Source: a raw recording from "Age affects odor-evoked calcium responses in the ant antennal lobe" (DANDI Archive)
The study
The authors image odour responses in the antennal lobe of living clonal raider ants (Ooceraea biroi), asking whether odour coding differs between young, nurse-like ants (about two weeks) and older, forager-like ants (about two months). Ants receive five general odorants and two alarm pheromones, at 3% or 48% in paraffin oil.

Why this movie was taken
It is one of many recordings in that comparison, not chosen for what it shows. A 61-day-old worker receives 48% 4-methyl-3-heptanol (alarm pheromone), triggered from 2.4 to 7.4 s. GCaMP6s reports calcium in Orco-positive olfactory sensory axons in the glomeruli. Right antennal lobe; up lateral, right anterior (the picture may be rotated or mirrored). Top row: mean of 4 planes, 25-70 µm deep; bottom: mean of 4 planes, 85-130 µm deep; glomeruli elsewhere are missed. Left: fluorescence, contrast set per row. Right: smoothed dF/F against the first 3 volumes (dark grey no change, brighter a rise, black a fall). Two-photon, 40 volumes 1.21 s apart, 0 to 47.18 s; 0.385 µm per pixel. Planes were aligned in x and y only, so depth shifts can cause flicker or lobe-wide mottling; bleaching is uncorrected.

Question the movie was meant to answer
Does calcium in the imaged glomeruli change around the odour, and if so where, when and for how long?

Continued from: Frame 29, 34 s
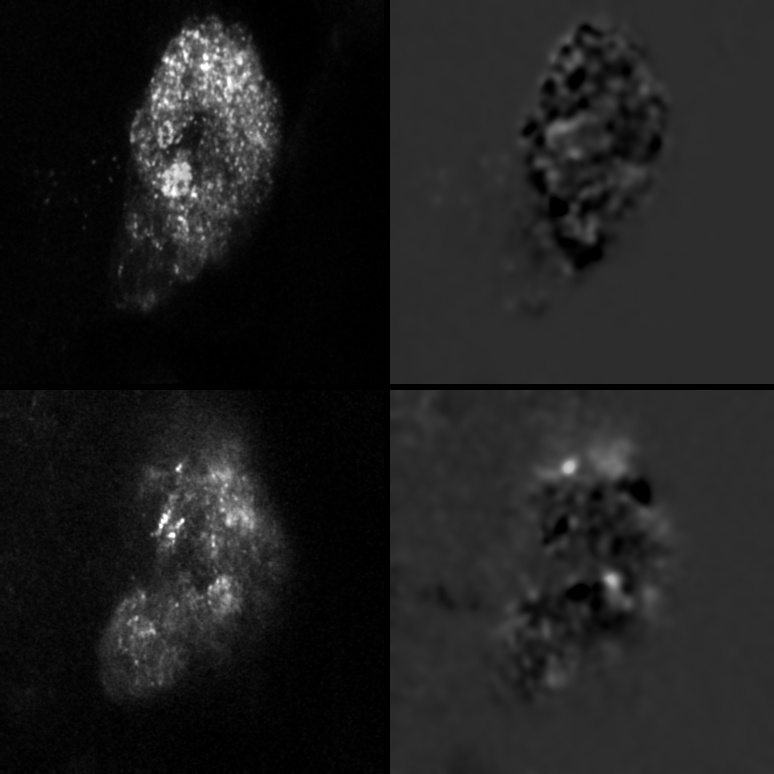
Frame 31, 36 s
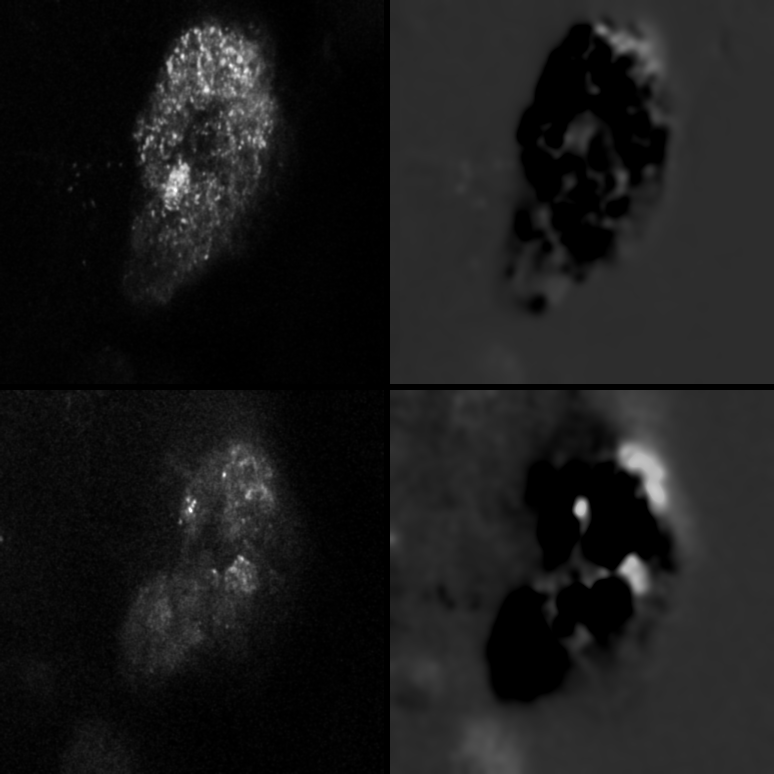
The antennal lobe lurches again about 29 s after the trigger ended, this time at both depths, and the sensory axons show no new response to the pheromone. They change little from 34 to 35 s, except that the spot beyond the posterior cluster fades and the lobule's small medial gain disappears, ruling the latter out as a response. The anterior-medial glomerulus still stands nearly 70% above baseline at 35 s, when the terminals lie close to their resting arrangement.

Within the next volume the deep lobe slides about 11 µm anteriorly and laterally. The posterior cluster, the anterior-medial glomerulus and the lobule's edge all move that way, leaving deep losses behind them and gains where bright terminals now lie. The lobule's puncta blur, the shallow ring vanishes and the compact patch narrows, so depth has changed too; calcium loss alone would not move these landmarks.

The anterior-medial gain travels with its glomerulus. Any bright glomerulus would do this, firing or not, so this volume cannot test its input. Muscle contraction probably drives the lurch, but similar jolts before odour prevent linking it to alarm.

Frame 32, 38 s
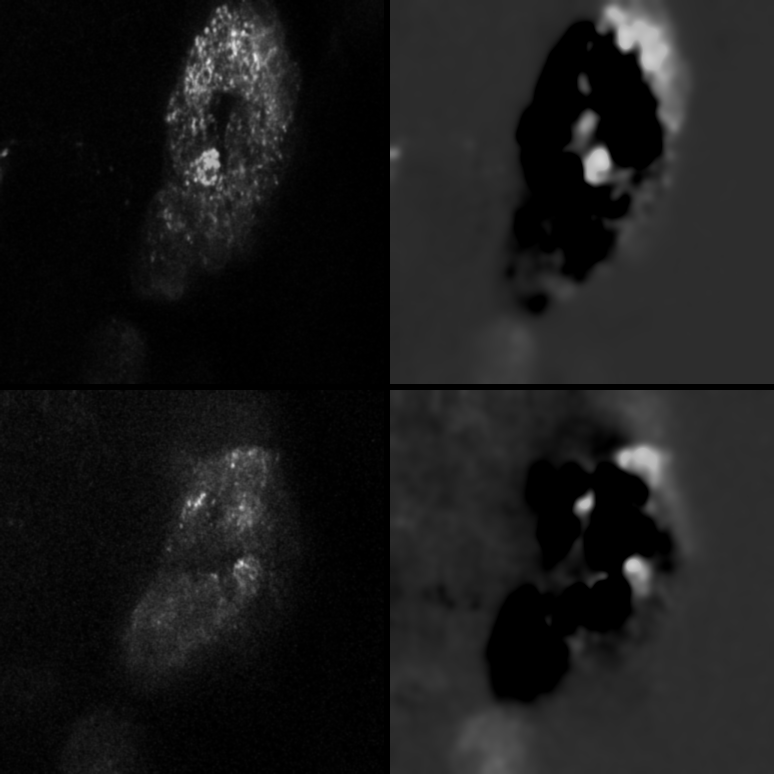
The antennal lobe has not sprung back as it did at 34 s. About 30 s after the trigger ended, its shallow part follows the deep part, sliding some 13 µm anteriorly and laterally within one volume. The shallow lobe carries its rim, core and compact patch along together, leaving losses across most of its former position and a broad gain along the anterior-lateral edge. The deep part has now been displaced for two volumes, so the movement, probably a muscle contraction, outlasts a single brief twitch.

The compact patch now shows its strongest gain, as a whole, but its already bright terminals have moved onto formerly dim tissue beside the core. They also resolve into a crisp, rounder cluster, so depth has changed too; this is not late recruitment by the pheromone.

The deep axons move less. The anterior-medial glomerulus shows a ring of terminals around a dimmer centre, and its gain again travels with it, while the posterior-medial lobule remains blurred. Calcium is effectively unreadable here.

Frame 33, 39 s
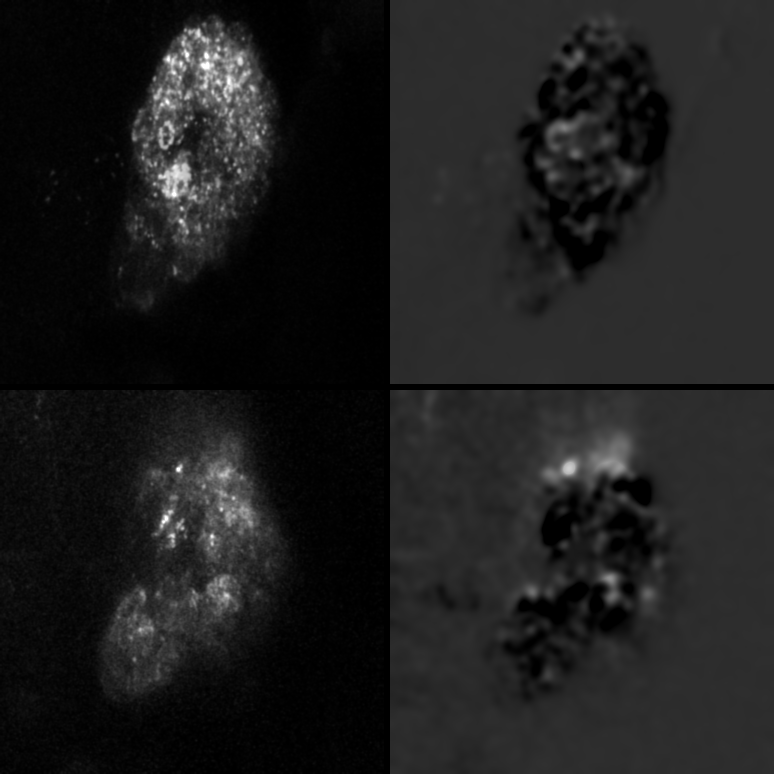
The antennal lobe springs back posteriorly and medially within one volume, about 31 s after the trigger ended, and the sensory axons return close to their resting arrangement without any new odour response. The black losses that covered most of both depths break up into mottling, so those terminals had been displaced rather than silenced. The compact patch loses its strong gain as it returns beside the core, and the ring posterior to the core is sharp again. The large sideways shift lasted only two volumes in the deep planes and one in the shallow, which suits a brief contraction.

In the deep planes, the posterior cluster regains its streaks as the spot beyond its lateral end and the lateral-rim gain reappear, the same pairing as before. The posterior-medial lobule recovers its outline without its former raised ring. The anterior-medial glomerulus returns with a gain of about 40% on its lateral side, less than the nearly 70% before the lurch. The drop may mean that its input is fading, but the surrounding terminals match their resting pattern less well than before, so part of it may be a residual change of depth.

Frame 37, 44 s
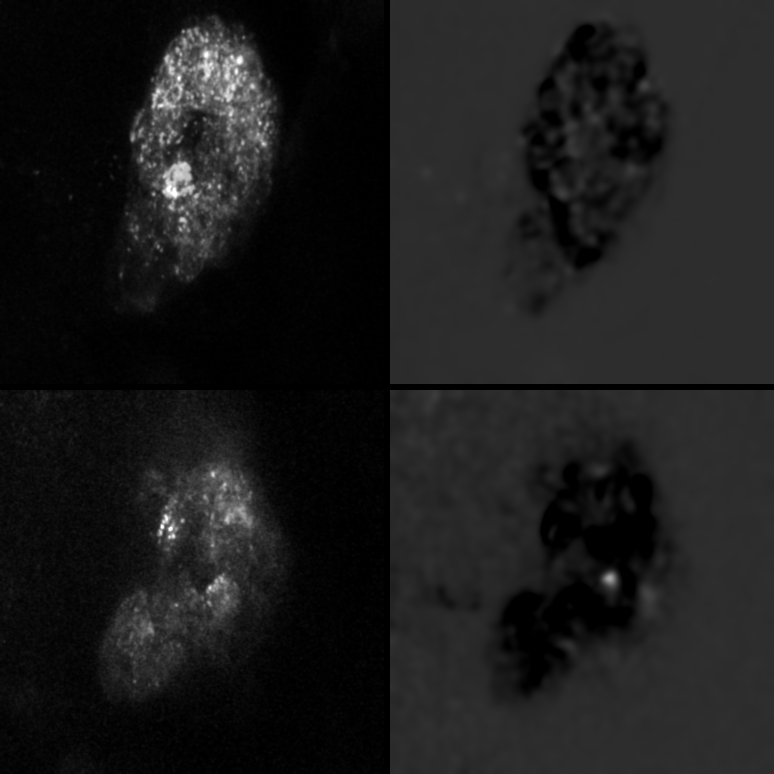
The brain settles for about three seconds, then slips in depth again, and the sensory axons show no new response some 36 s after the trigger ended. From 39 to 42 s the terminals hold nearly the same arrangement, with only a brief strengthening of the lateral-rim gain at 40 s, and the anterior-medial glomerulus keeps a steady gain of about 40-50%. By 44 s, within one volume, the lateral-rim gain and the spot beyond the posterior cluster vanish, the cluster's streaks collapse into compact puncta, and most of the deep lobe and posterior-medial lobule drop below baseline. The shallow ring disappears too, while the lobe's outlines barely move sideways.

This repeats the combination seen at 31 s, so the brain probably has a few recurring positions. Presynaptic inhibition could lower terminal calcium, but would not rearrange puncta; bleaching would be gradual. The anterior-medial gain shrinks to a spot on its glomerulus's posterior-lateral edge, yet remains about 40% above baseline there while the lobe around it falls by a third. That spot is smaller than at 31 s, as expected if the input is waning. The compact shallow patch stays bright without a gain.

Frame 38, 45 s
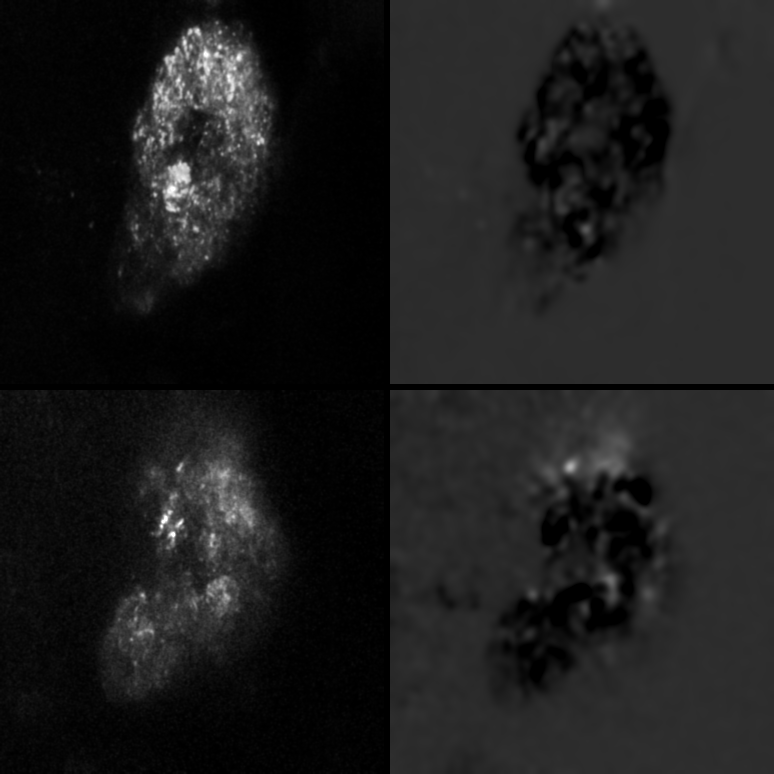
The brain moves out of the position it took at 44 s within one volume, and the sensory axons again show no odour response, about 37 s after the trigger ended. In the deep planes, the posterior cluster's compact puncta draw out into streaks, and the spot beyond its lateral end returns together with the diffuse lateral-rim gain. This familiar pairing supports a few recurring brain positions over repeated firing of the same axons.

The posterior-medial lobule regains some signal and sharper terminal outlines, though losses remain, so the 44 s dimming was largely reversible and did not reflect lasting inhibition. In the anterior-medial glomerulus, the compact bright spot breaks into a weaker, patchy arc beside dark neighbours, which again suggests different parts of its rind being sampled.

The shallow puncta stretch along the medial–lateral axis and the compact patch elongates medially without a whole-patch gain, so these axons were probably moving during the scan. Their deepening losses therefore cannot be read as falling calcium.

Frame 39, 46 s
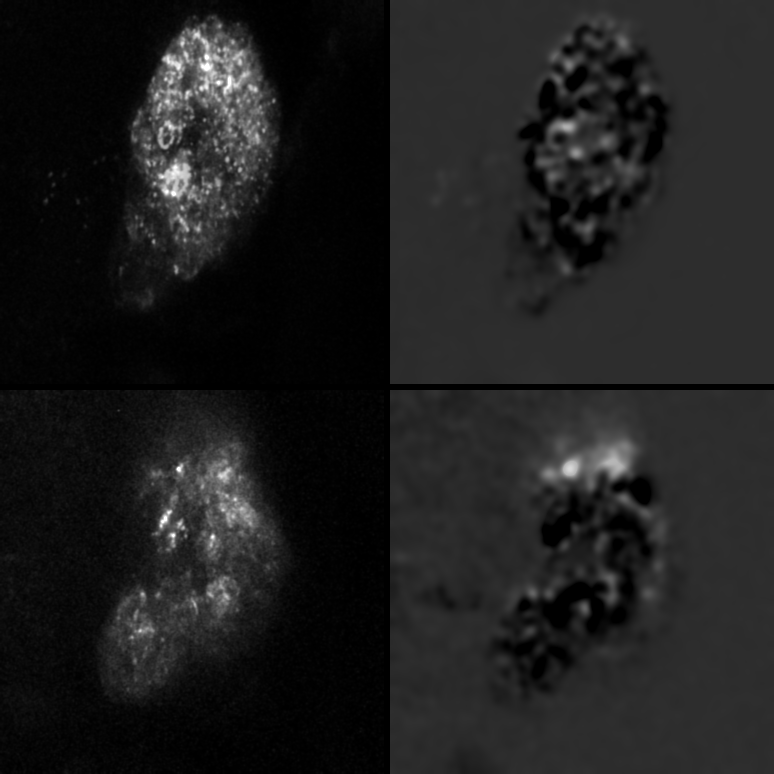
The shallow brain settles back toward a familiar position about 39 s after the trigger ended, and the sensory axons show no new response. Stretched terminals become discrete puncta, the ring posterior to the core reappears in sharp outline, and the compact patch rounds up. Broad losses break into mottled gains and losses at the same time, supporting the view that these axons were moving at 45 s, not silenced.

In the deep planes, the lateral-rim gain and the spot beyond the posterior cluster strengthen together, with losses just medial to them, as expected if bright terminals were displaced laterally. The anterior-medial glomerulus regains a rounded outline, but its lateral gain is down to about 20%, roughly a quarter of its plateau, and the posterior-medial lobule barely changes.

The anterior-medial glomerulus has thus risen after the odour, held a long plateau and largely declined. Movement has stepped this decline, so its exact course is uncertain, and weaker responses elsewhere could still be hidden.

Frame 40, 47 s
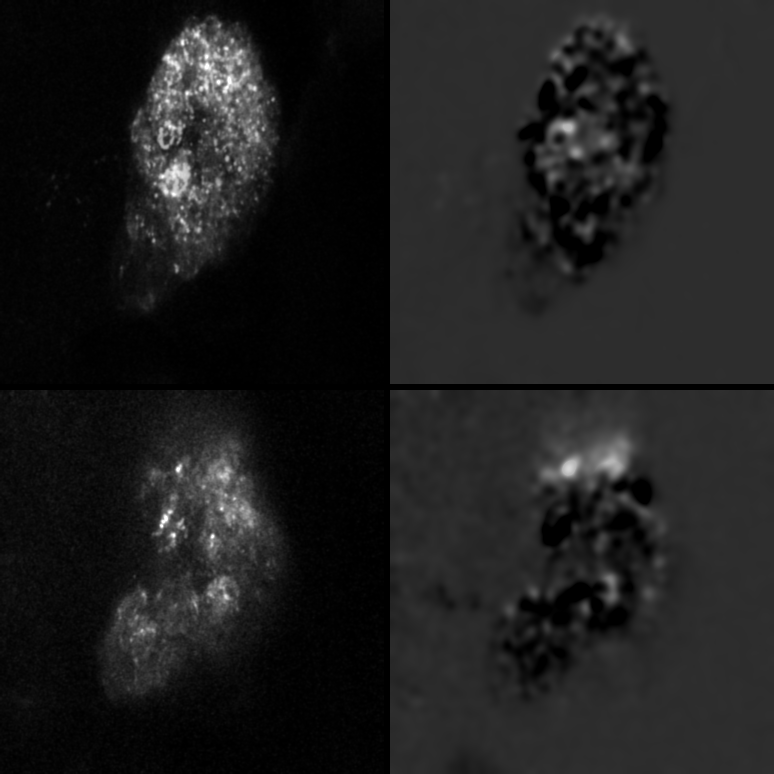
The sensory axons end the recording in almost the arrangement they held a second ago, with only a remnant of the earlier signal visible nearly 40 s after the trigger ended. The lateral-rim gain and the spot beyond the posterior cluster persist while the brain is nearly still, as expected if it rests slightly displaced from its baseline position. The anterior-medial glomerulus keeps a gain of about 20-30% along its lateral edge. The shallow ring posterior to the core and the compact patch stay sharp.

Across the movie, the anterior-medial glomerulus is the most probable site of input driven by 4-methyl-3-heptanol. It rose within about 2.5 s of the trigger, held a plateau near 80% past 20 s, and kept that gain through jolts that dimmed the tissue around it. A matching site also rises and stays raised in three other recordings of this pheromone, one of them from this ant, and not when this ant receives isopropanol. The lobule ring, which rose and fell between about 5 and 28 s, is a weaker candidate. The remaining losses probably combine displacement with some bleaching. Other responses could be masked by movement or lie in unsampled glomeruli.

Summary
Orco-positive sensory neurons carry odour information from the antenna to antennal-lobe glomeruli, where spikes admit calcium into their terminals. GCaMP6s reports that input, not the lobe's output. The axons began at rest, then dimmed and recovered at 1–2 s, before odour, showing that brain movement alone changes the signal. After the pheromone trigger (2.4–7.4 s), several deep groups brightened. An anterior-medial glomerulus rose from 5 s, reached nearly 80% above baseline by 10 s, held that to about 22 s, was still near 70% at 35 s, and fell to 20–30% by 47 s. A fainter spot anterior to it followed a similar course. A glomerulus-sized patch in the posterior-medial lobule rose from about 5 s, peaked near 45% at 10 s, resolved into a ring and faded by 28–31 s. An anterior-lateral patch rose beside a dark neighbour and faded. From 31 s the brain moved more strongly, with lurches at 33 and 36–38 s (up to about 13 µm) and near-recoveries at 34 and 39 s. Most other late gains and losses reflect displacement, with some bleaching.

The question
Probably yes, sparsely. The anterior-medial glomerulus is the best-supported response to 4-methyl-3-heptanol: it starts within about 2.5 s of the trigger and lasts at least 30 s. At 12 s the surrounding terminals lie almost as at rest, yet it is raised; at 15 and 31 s the lobe dims and it does not. A matching glomerulus rises in three other recordings of this pheromone, from this ant and two others, and not with isopropanol in this ant. Its exact size and decay are uncertain because movement intrudes. The lobule glomerulus (about 5 to 28 s) is possible, since its decline overlaps depth changes and no clear counterpart stands out in those recordings. The anterior-lateral patch and lateral-rim gain are more likely displacement. No widespread recruitment is evident, and weak responses or unsampled glomeruli remain possible.

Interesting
1. The anterior-medial signal far outlasts the 5 s odour pulse, as it does in the other recordings of this pheromone. Vapour could linger, or these neurons could keep firing. I am fairly confident of the persistence, not of its cause. Measuring vapour at the antenna, with spike recordings from the sensory neurons, would separate these.

2. Sensory terminals form rings around dimmer centres, including one posterior to the shallow core (39 and 47 s). They probably mark glomerular rinds, leaving the centre to other neurites. I am fairly confident of the rings, less of the wiring; a synaptic marker with labelled projection neurons could test it. The compact shallow patch stays bright without responding; dense axons, high reporter level or spontaneous firing could explain it, and a calcium-insensitive red protein would help.

3. The brain revisits similar positions, and its largest lurches come 25–30 s after odour onset or later. Muscle contraction probably drives them. Very similar lurches, from about 30 s, occur when this ant receives isopropanol, so they are not specific to alarm. Oil-only trials with video of the ant could show what triggers them.

